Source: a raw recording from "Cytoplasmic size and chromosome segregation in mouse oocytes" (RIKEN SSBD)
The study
The authors artificially halve or double the cytoplasm of mouse oocytes, film them alongside controls during meiosis I, and ask whether cytoplasmic size affects the spindle, which forms without centrosomes, and chromosome segregation.

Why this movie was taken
It is one of many recordings made to compare oocytes of different cytoplasmic size. Whether this one is halved, doubled or control was not recorded, nor was its genotype or its stage at the first frame. Left panel: confocal fluorescence, maximum projection of 11 planes 4 µm apart; green (EGFP) is probably spindle microtubules and magenta (mCherry) probably chromosomes, both inferred. Right panel: transmitted light, middle plane only. 162 frames, about 5.17 min apart, 0 to 832.1 min; 0.119 µm per pixel, 53 µm field per panel. Frames are smoothed, with fixed contrast per channel, so a weak channel may show mostly background; bleaching is uncorrected. Thirty-three frames are missing and black. Jumps of the whole field are probably the microscope re-centring on the chromosomes.

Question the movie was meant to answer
How do the green and magenta signals change in arrangement and position over time in this oocyte, and do the chromosomes segregate during the recording, and if so when and how?

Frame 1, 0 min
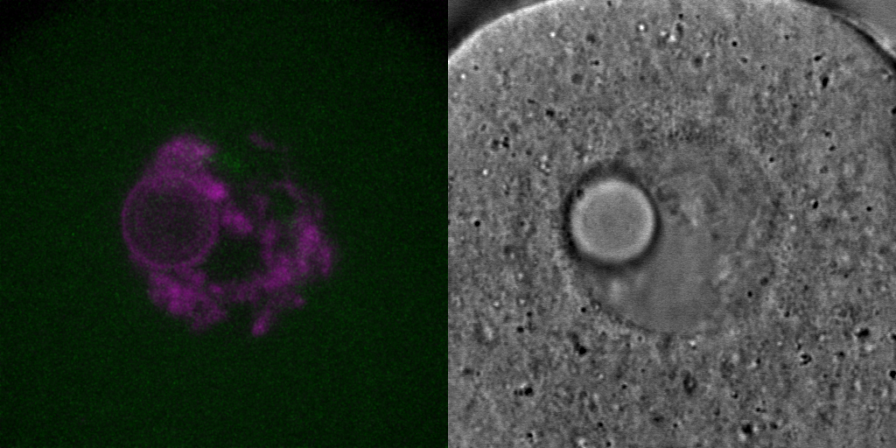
This mouse oocyte is still in prophase I arrest or just leaving it, with its germinal vesicle (the large nucleus) apparently intact. Transmitted light shows a smooth nucleus about 24 µm across within granular cytoplasm, holding one refractile nucleolus of about 10 µm. The probable chromosome marker rims that nucleolus, as in the surrounded-nucleolus state of fully grown, meiotically competent oocytes. It also labels clumps and strands elsewhere in the nucleus, so individual bivalents have not yet condensed out. The nuclear border is soft in places, which may mean breakdown is near, but one frame cannot show that.

The probable microtubule marker is diffuse through the cytoplasm, apart from a faint patch at the nuclear edge that could be an early microtubule-organizing centre. No spindle exists yet.

In mouse oocytes generally, Cdk1 activation dissolves the envelope, and many acentriolar organizing centres, aided by chromatin-driven nucleation, build a microtubule ball that becomes bipolar over hours. Bivalents align, the spindle moves to the cortex, and homologues separate as a polar body is extruded. The study asks whether cytoplasmic volume, which sets the supply of spindle components and dilutes nuclear factors and checkpoint signals, alters this. This oocyte's size class is unknown.

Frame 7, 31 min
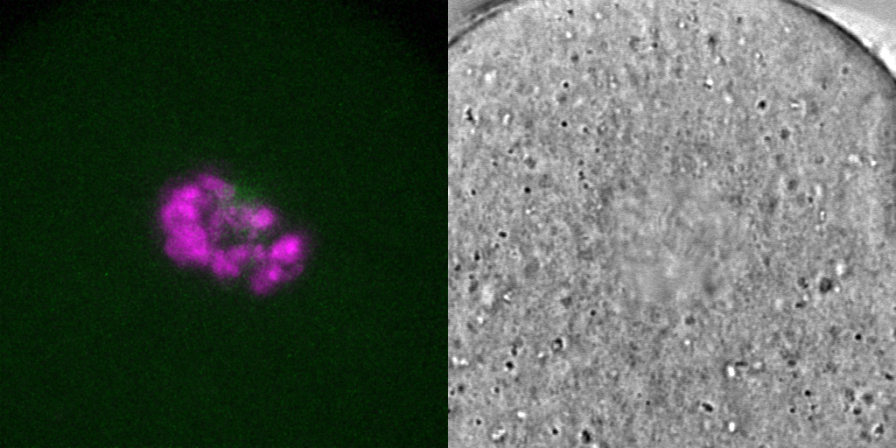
The oocyte has resumed meiosis: germinal vesicle breakdown falls between 10 and 16 min. The nuclear border and nucleolus are crisp at 10 min and gone one frame later, so the soft border noted at 0 min was probably focus, not early breakdown. In mouse oocytes generally, Cdk1 phosphorylation disassembles lamina, pores and nucleolus. A blurred, granule-poor patch still marks where nucleoplasm is mixing with cytoplasm.

The chromatin loses its scaffold and gathers inward. Its perinucleolar rim, about 11 µm across, shrinks to a thick ring with a small hollow at 16 min and fills in by 26 to 31 min. The whole set contracts from about 25 µm to a lumpy mass roughly 18 µm long. Its brightening fits condensation and crowding, though individual bivalents remain unresolved.

The probable microtubule marker forms a faint, persistent haze on one side of the chromatin, clearer from 21 min, where the early patch lay. This probably marks organizing centres beginning nucleation; there is no spindle yet.

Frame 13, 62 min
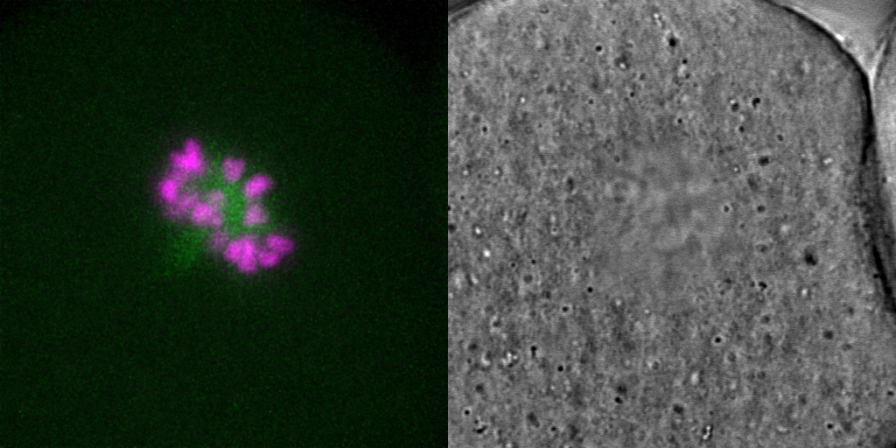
The bivalents are individualizing while microtubule assembly expands around and among them: this is early prometaphase, about 46 to 52 min after germinal vesicle breakdown. The lumpy chromatin mass opens progressively from 36 min, and by 57 to 62 min it has resolved into compact bodies about 3 µm wide. Roughly a dozen are distinguishable, fewer than the 20 bivalents expected in mouse, so several still overlap in projection. The set remains about 18 to 20 µm long, so this is continued condensation and local separation, not segregation.

The probable microtubule marker is no longer one-sided. A second haze appears across the chromatin by 36 to 41 min, and from 52 min signal strengthens between the bodies, leaving many around a microtubule-rich core. Growing microtubules probably push or carry bivalents outward, as when a chromosome belt forms in other mouse oocytes, but no complete belt is evident here. The two outer patches could be organizing centres; nothing yet shows they are poles. The granule-poor region persists, so organelles remain largely excluded.

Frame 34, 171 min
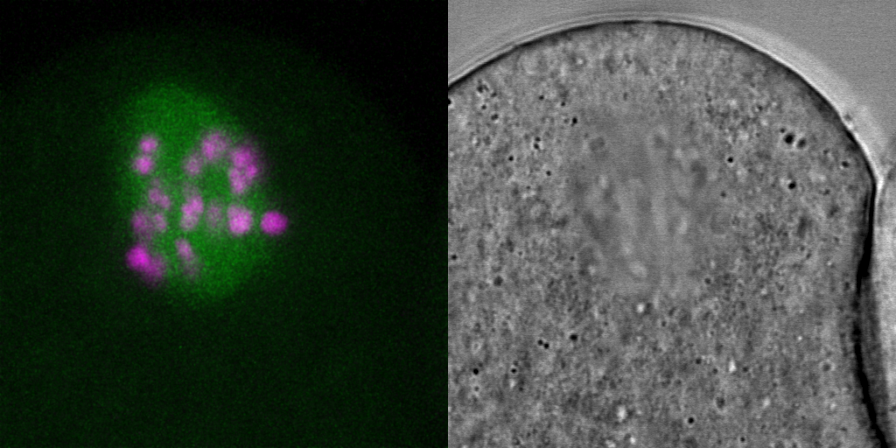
The microtubule mass goes from a ball to a probably bipolar spindle, taking this oocyte into later prometaphase about 2.6 h after germinal vesicle breakdown. By 98 to 114 min, microtubules fill a body about 20 µm across, and the bivalents sit mostly around its margin, supporting the idea that growing microtubules carry them outward. That arrangement persists to 134 min. Microtubules then extend past the chromosomes on the side facing the nearest cortex by 155 min, and by 171 min both ends are chromosome-free and the mass is about 26 µm long.

Several bivalents now lie inside it as paired lobes along its long axis, and transmitted light shows parallel streaks, consistent with fibres. The lobes probably reflect kinetochores being pulled toward opposite poles, not segregation; alignment is incomplete. In other mouse oocytes, kinesin-5 sliding drives such elongation. A belt seen end-on that then tilted could explain part of the change. Migration toward the cortex is not established.

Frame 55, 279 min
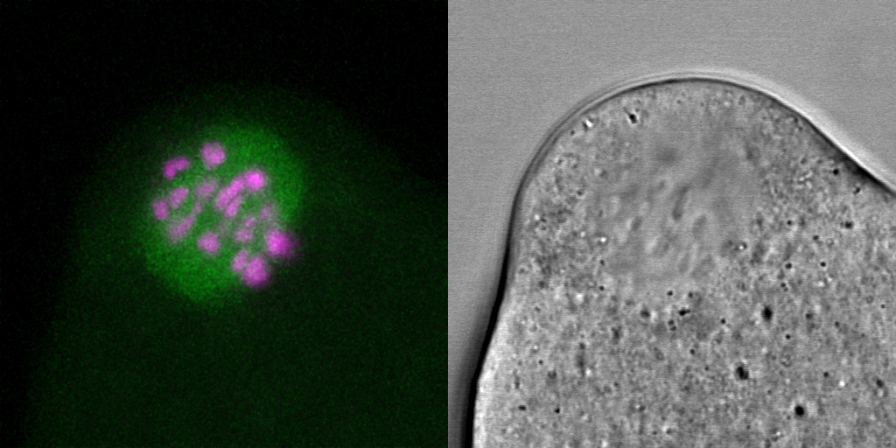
The bivalents move toward the spindle equator, but the oocyte is still in late prometaphase about 4.4 h after germinal vesicle breakdown, with no segregation. By 207 min most lie in an oblique band between two chromosome-free microtubule ends, with one outlier, which strengthens the bipolar reading.

The later spreading is probably the spindle tilting rather than alignment being lost. At 258 min the microtubule body loses its projecting ends, bivalents shorten to dots and fill a disc about 18 µm across, as expected in a view down the pole. About 19 bodies are distinguishable there, close to 20 intact bivalents. By 279 min stretched bivalents and free ends reappear along a more oblique axis, suggesting kinetochore tension, though the plate is not tight.

The chromosome centre's projected distance from the nearest cortex drops from about 22 to 16 µm. This could be early migration, which in other mouse oocytes depends on actin, but the cortical outline also narrows and the cell may have rolled.

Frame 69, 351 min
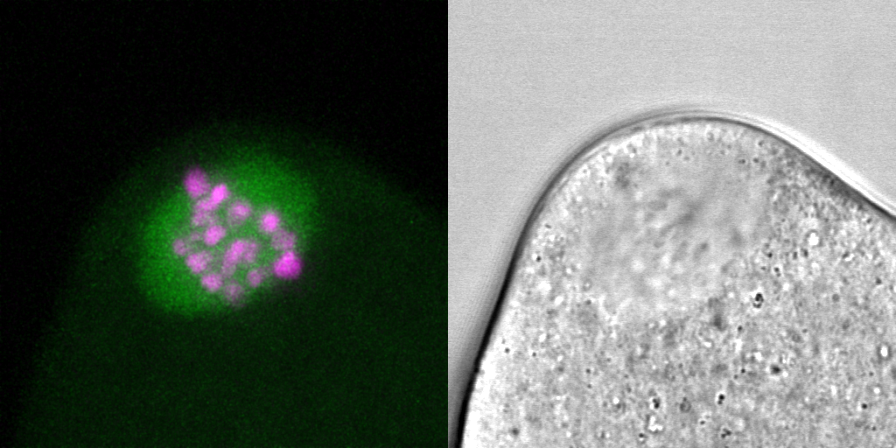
The bivalents now form a recognisable equatorial plate, about 5.2 h after germinal vesicle breakdown, and no homologues have separated. At 326 min most crowd into an oblique band about 18 µm long, between two broad, chromosome-free microtubule ends of a body roughly 28 µm long. This is the clearest evidence yet for bipolarity, and blunt ends are usual for acentrosomal spindles. One bivalent sits loosely at the plate's edge, so alignment is near metaphase but not complete.

The reopening at 341 to 351 min looks like loss of alignment, but is more probably the same plate tilting toward face-on: bivalents shorten to dots and spread while both free ends persist, and no two chromosome sets move poleward. Some individual oscillation cannot be excluded.

The spindle does not clearly migrate. Its chromosomes stay about 15 µm from the nearest cortex, and both poles lie roughly alongside that cortex. The concave shoulder beside the bulge smooths out, reflecting cortical relaxation or cell rolling, so the earlier hint of migration remains unsupported.

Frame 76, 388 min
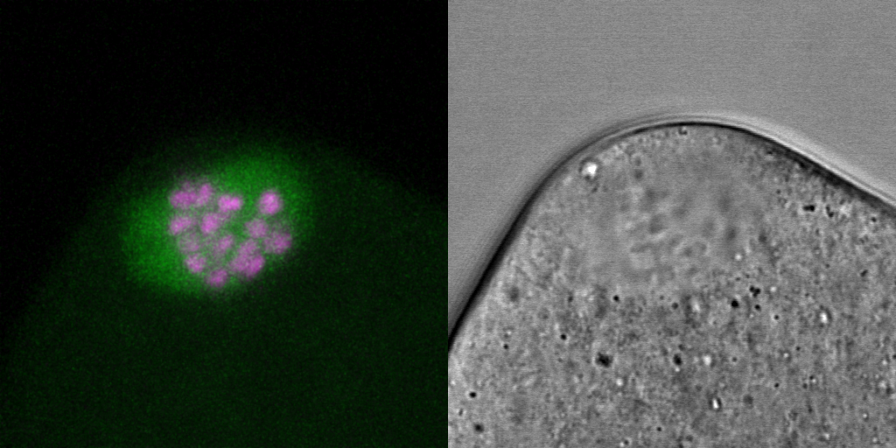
The bivalents remain together in a tilted plate about 6.2 h after germinal vesicle breakdown, so this oocyte is still in late prometaphase or near metaphase I, without visible anaphase. The plate becomes slightly more compact in projection: the bodies at its two far edges at 351 min draw in, and its longest dimension falls from about 18 to 15 to 16 µm. Gathering of bivalents and further tilting could both contribute.

At 377 min, several bivalents look stretched and a gap divides the set, resembling early separation. The gap partly refills by 382 to 388 min and neither group advances poleward, so this is more likely an oblique view of the plate with kinetochores under tension.

Microtubules still extend beyond the chromosomes on both sides, supporting persistent bipolarity. The chromosomes lie about 14 to 15 µm from the cortex, at most 1 to 2 µm nearer than at 351 min, so any approach is small. The oocyte's bulge broadens as one flank slopes outward, probably through rolling or cortical relaxation.

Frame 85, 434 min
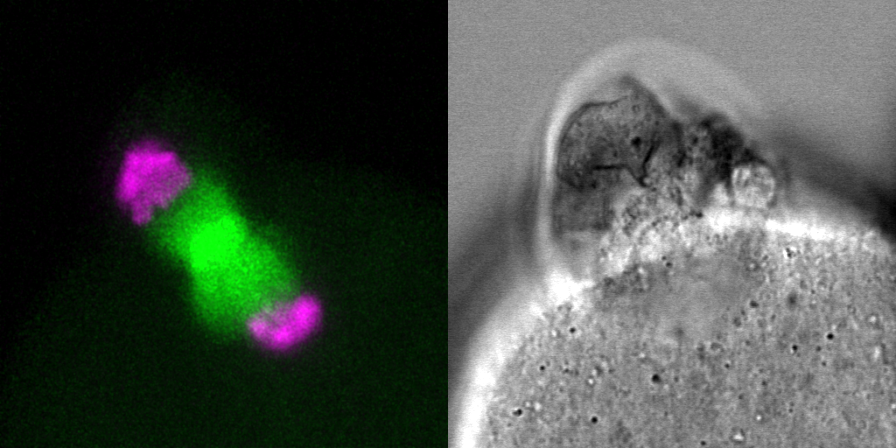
The oocyte segregates its chromosomes and begins extruding the first polar body, so the earlier non-anaphase reading holds. One set is still present at 398 min; after a gap in the recording, 413 min shows two, placing anaphase onset about 6.4 to 6.7 h after germinal vesicle breakdown. These are presumably homologues, released as APC/C activates separase, which cleaves arm cohesin.

The sets first look like open rings about 15 µm apart, then reach roughly 23 to 24 µm by 434 min while compacting and brightening. Spindle elongation probably drives much of this, though tilt affects the distances. The midzone is clear of chromosomes from 418 min, but earlier laggards could be missed.

The cortex bulges over one set by 413 min. By 434 min a set lies in the protrusion, and microtubules narrow and intensify near its neck, as expected when a furrow squeezes the midzone. In other mouse oocytes, Cdk1 loss at anaphase drives the spindle into the cortex and makes it protrude [PMC6168559]. The set now in the protrusion may not be the one first under the bulge: between 424 and 429 min the spindle axis swings about 47° and the protrusion appears over the opposite end. The smallest rotation would exchange the sets, but the oocyte may instead have rolled, so they cannot be matched. Complete abscission is not shown.

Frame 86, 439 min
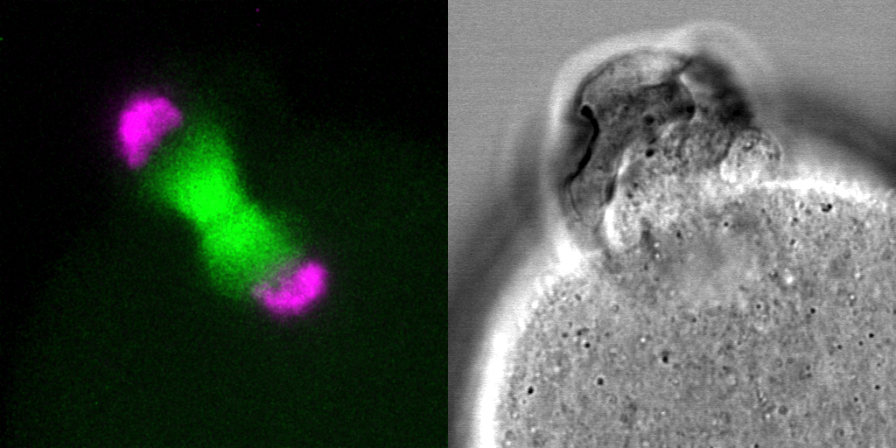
Late anaphase I continues into cytokinesis, with the spindle still elongating and a furrow probably tightening around its middle. The two chromosome sets move from about 23 to 25.5 µm apart. The oocyte's set keeps nearly the same position relative to the cortex, so most of the added separation comes from the polar-body set moving outward, though a change in tilt could contribute. Antiparallel sliding in the midzone would produce this, perhaps helped by cortical outflow.

The microtubules form a clearer hourglass. Their waist narrows from roughly 8.5 to 7 µm near the base of the protrusion, and the single bright focus spreads into signal on both sides of it. This fits actomyosin compressing midzone bundles, but no midbody or abscission is visible.

The polar-body set compacts from a broad, tilted patch to a tighter cap, now resembling its partner. That probably combines chromosome clustering with a more edge-on view. No laggards or chromatin bridges appear between the sets.

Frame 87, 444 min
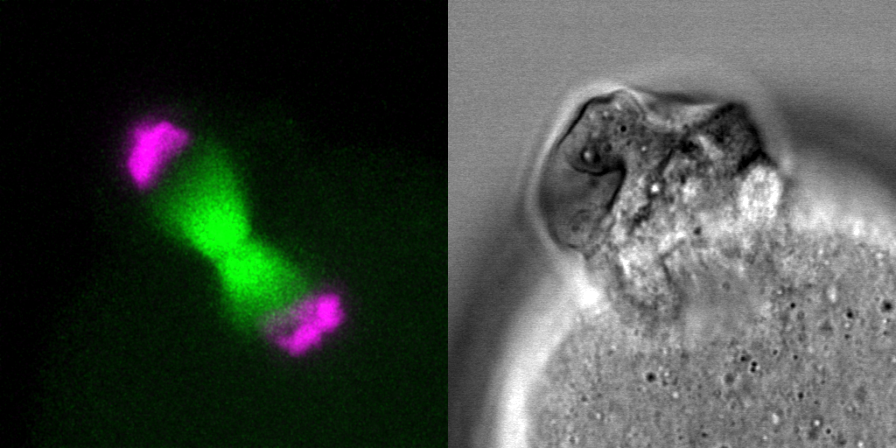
Cytokinesis tightens as spindle elongation appears to slow. The microtubule waist narrows from roughly 7 to 5 µm, sharpening the hourglass at the base of the protrusion, probably because an actomyosin ring is gathering antiparallel midzone bundles. Signal concentrates on both sides of this constriction and fades toward the chromosomes, consistent with microtubules persisting mainly in the central spindle while those nearer the chromosomes thin out. The two halves remain joined, so abscission is not evident.

The chromosome sets separate only slightly, from about 25.5 to 26.5 to 27 µm. The polar-body set still seems to account for most of this, but so small a gain could reflect tilt. It remains a compact cap, while the oocyte's set reopens into a hollow, lumpy band, probably a tilted ring rather than decondensation. No lagging chromosome or bridge is visible, which supports clean segregation within the projection's limits.

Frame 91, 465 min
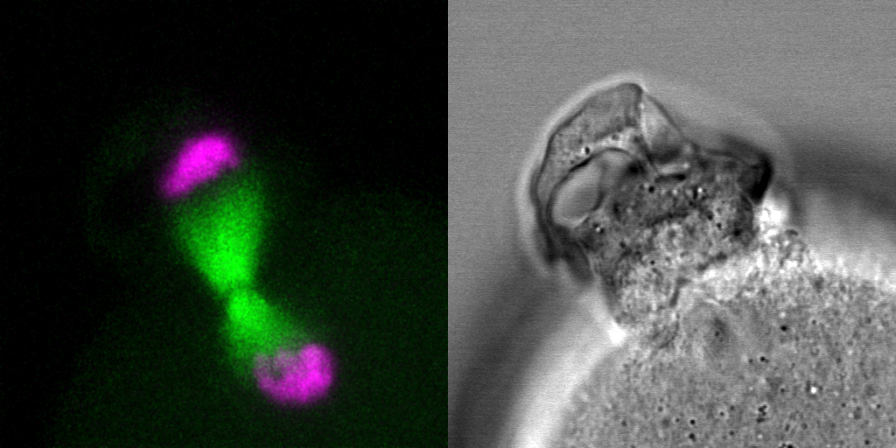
The spindle has stopped elongating while cytokinesis continues, so this oocyte passes from late anaphase I into telophase-like division. The chromosome sets stay about 27 to 28 µm apart throughout, but the microtubule waist narrows from roughly 5 to 3.5 µm, mostly between 450 and 460 min. The waist also shifts along the spindle: it now lies about 16 µm from the polar-body chromosomes and 11.5 µm from the oocyte's, instead of 15 and 13 µm at 444 min. The polar body therefore keeps the longer part of the central spindle, probably because its half extends while the furrow presses toward the oocyte. A thin dim band crosses the waist by 460 min, probably the packed antiparallel overlap of a forming midbody, which often excludes microtubule labels. The halves still meet, so abscission is not shown.

The spindle axis turns about 15° toward the perpendicular of the oocyte surface, perhaps as the furrow repositions the central spindle, though rolling may contribute.

The polar body's surface is very active: clear, granule-poor bulges change place and shape between frames, resembling blebs driven by cortical contraction.

The polar-body chromosomes form a smooth cap, while the oocyte's set rounds into a hollow basket, probably a ring seen more face-on. No laggard or bridge is visible.

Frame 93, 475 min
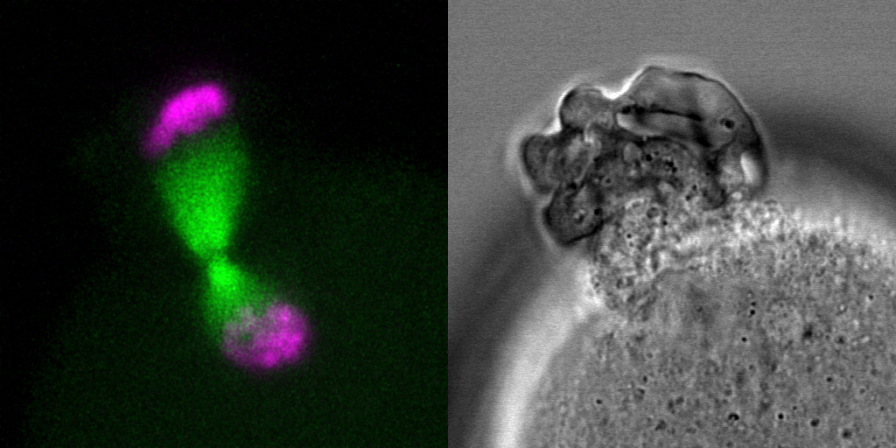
Cytokinesis continues to tighten around a central spindle that is barely lengthening. The microtubule waist narrows from about 3.5 to 2.5 to 3 µm while the chromosome sets stay about 28 µm apart, so ring constriction is the main change. The waist keeps shifting toward the oocyte's chromosomes and is now about 18 µm from the polar-body set and 10.5 µm from the oocyte's. A faint dim band still crosses it, which supports the forming-midbody reading, but the two halves still meet and abscission is not shown.

Both halves of the spindle lose a little marker signal, by a similar fraction, so the dimming does not show selective loss in the polar body. Slow depolymerization would explain it, though bleaching could too.

The polar body remodels its surface strongly: the large clear bulge on one flank gives way to several rounded lobes, and a broad clear bulge now lies on the opposite flank. This rapid turnover strengthens the blebbing interpretation.

The polar-body chromosomes now form a curved bar. The oocyte's set opens into a larger hollow basket whose peak signal falls while its total barely changes, so its chromosomes are probably loosening or tilting rather than being lost from view. No laggard or bridge is visible.

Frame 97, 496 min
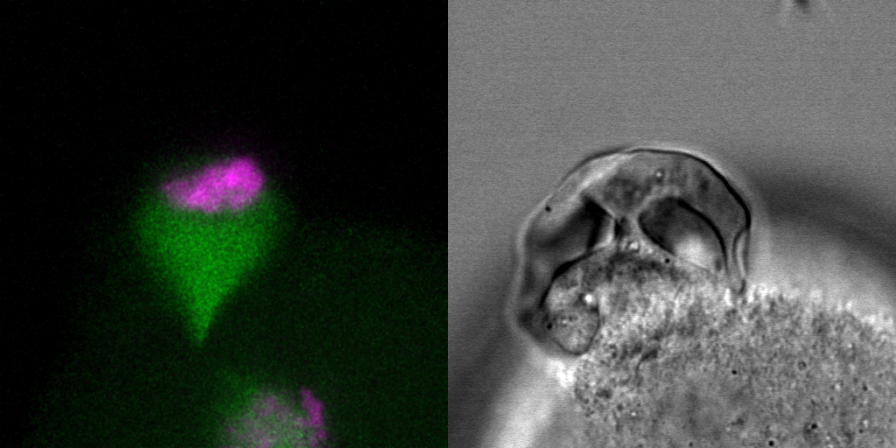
The two daughters' microtubule arrays part, so the central spindle that linked them is breaking down, and the oocyte seems to be turning toward meiosis II. The chromosome sets draw apart again, from about 28 to 31 µm between 475 and 491 min, as the waist thins. The halves taper to a shared point through 486 min. By 491 min a gap of about 3 µm separates them, and it widens to about 4 to 5 µm by 496 min. Loss of the link may release the two ends, or the polar body may pull outward. Midbody material that excludes the label could span the gap, so membrane abscission remains unproven.

The oocyte's half-spindle loses about a third of its signal from 475 to 491 min, while the polar-body half keeps its total and broadens. The oocyte's chromosomes loosen into separate dots across a disc of about 11 µm. By 496 min microtubule signal lies among them, probably early meiosis II assembly, which in mouse oocytes generally follows without nuclear re-formation, though a view along the remnant could look similar.

No bridge is visible between the sets. The polar body's lobes give way to a smoother dome with large clear compartments, suggesting its cortical contractions are easing.

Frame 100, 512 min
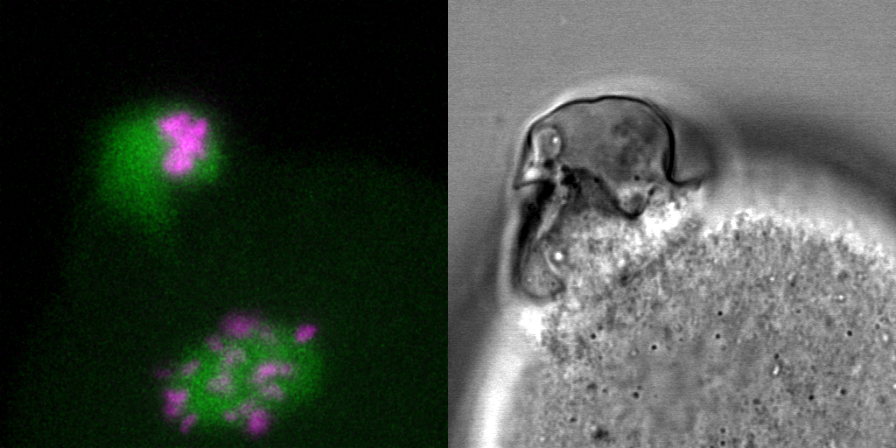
The oocyte is building its meiosis II spindle while the polar body dismantles its share of the first. In the oocyte, about 16 to 18 separate bodies, presumably dyads (20 expected), lie in and around a brightening microtubule mass about 17 by 13 µm. This strengthens the assembly reading from 496 min, and no nucleus re-forms, as expected when Cdk1 activity rises again. No poles or aligned plate are evident. The set was partly out of view until 506 to 512 min, so its expansion is hard to time.

The polar body's microtubule cone loses its tapered tip from 501 min and becomes a rounded haze beside the chromosomes by 512 min, probably by depolymerization. Its chromosomes shrink in projection to a lobed clump about 6 by 8 µm, through clustering or rotation. No microtubules visibly bridge the daughters, but membrane abscission remains unproven.

The polar-body dome narrows, folds and loses its clear spaces, so my suggestion that its contractions were easing was premature; some spaces may have been clefts.

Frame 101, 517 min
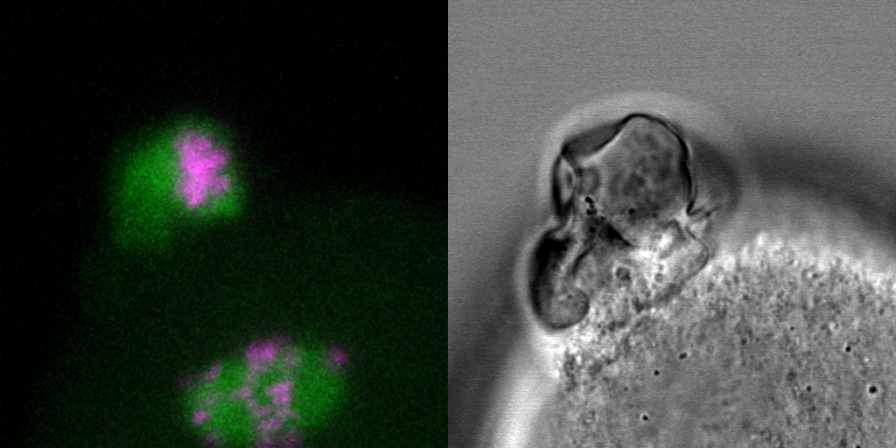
The oocyte's meiosis II spindle probably begins to organize along an axis. Where the dyads were scattered through one microtubule mass at 512 min, many now crowd into a band across its middle, with a chromosome-poor microtubule lobe on each side. The mass stays about 19 to 20 µm long, so the change is mainly internal sorting, as expected if motors focus two poles and kinetochore attachments draw dyads inward. A turn in viewing angle could contribute, and with several dyads still at the margins and one edge cut off by the field, this is not metaphase II.

The polar body keeps reshaping: its dome rounds up and a side lobe swells at its base. A thin edge now runs between its base and the oocyte, probably a deepening cleft or one entering focus, but abscission remains unproven. Its diffuse microtubule-marker haze persists without a spindle, and its chromosomes stay clumped. Both chromosome sets shift together, still about 28 µm apart, which suggests movement of the whole cell or field.

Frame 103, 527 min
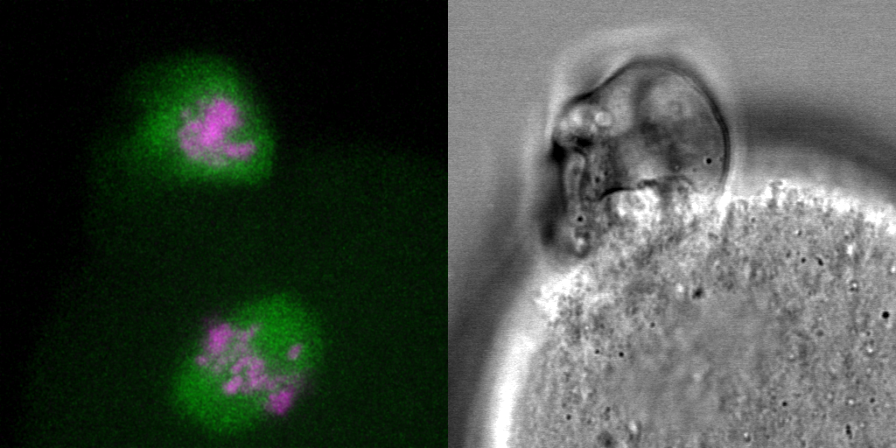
The oocyte's meiosis II spindle now looks bipolar, taking it into prometaphase II about 1.9 to 2.2 h after anaphase I onset. The dyads form an oblique band roughly 14 to 16 µm long between two broad, chromosome-poor microtubule lobes. With the whole mass back in view, this strengthens the sorting seen at 517 min. One dyad lies within a lobe and the band is ragged, so attachment and alignment are unfinished. Compared with its last complete view at 512 min, the spindle's long axis has turned about 20° and lies roughly along the surface beneath the polar body, perhaps through spindle rotation or cell rolling; the sets remain about 28 µm apart.

The polar body still reshapes quickly: its angular, cleft dome becomes smooth and round, and its side lobe shrinks or leaves focus, as blebs do when retracted. Its chromosome clump loosens into an open, lobed cluster about 9 µm across within a diffuse microtubule-marker haze, without an organized spindle. A sharp edge now underlies part of the dome, higher than the edge at 517 min, so that earlier line may have been a surface fold; abscission remains unproven.

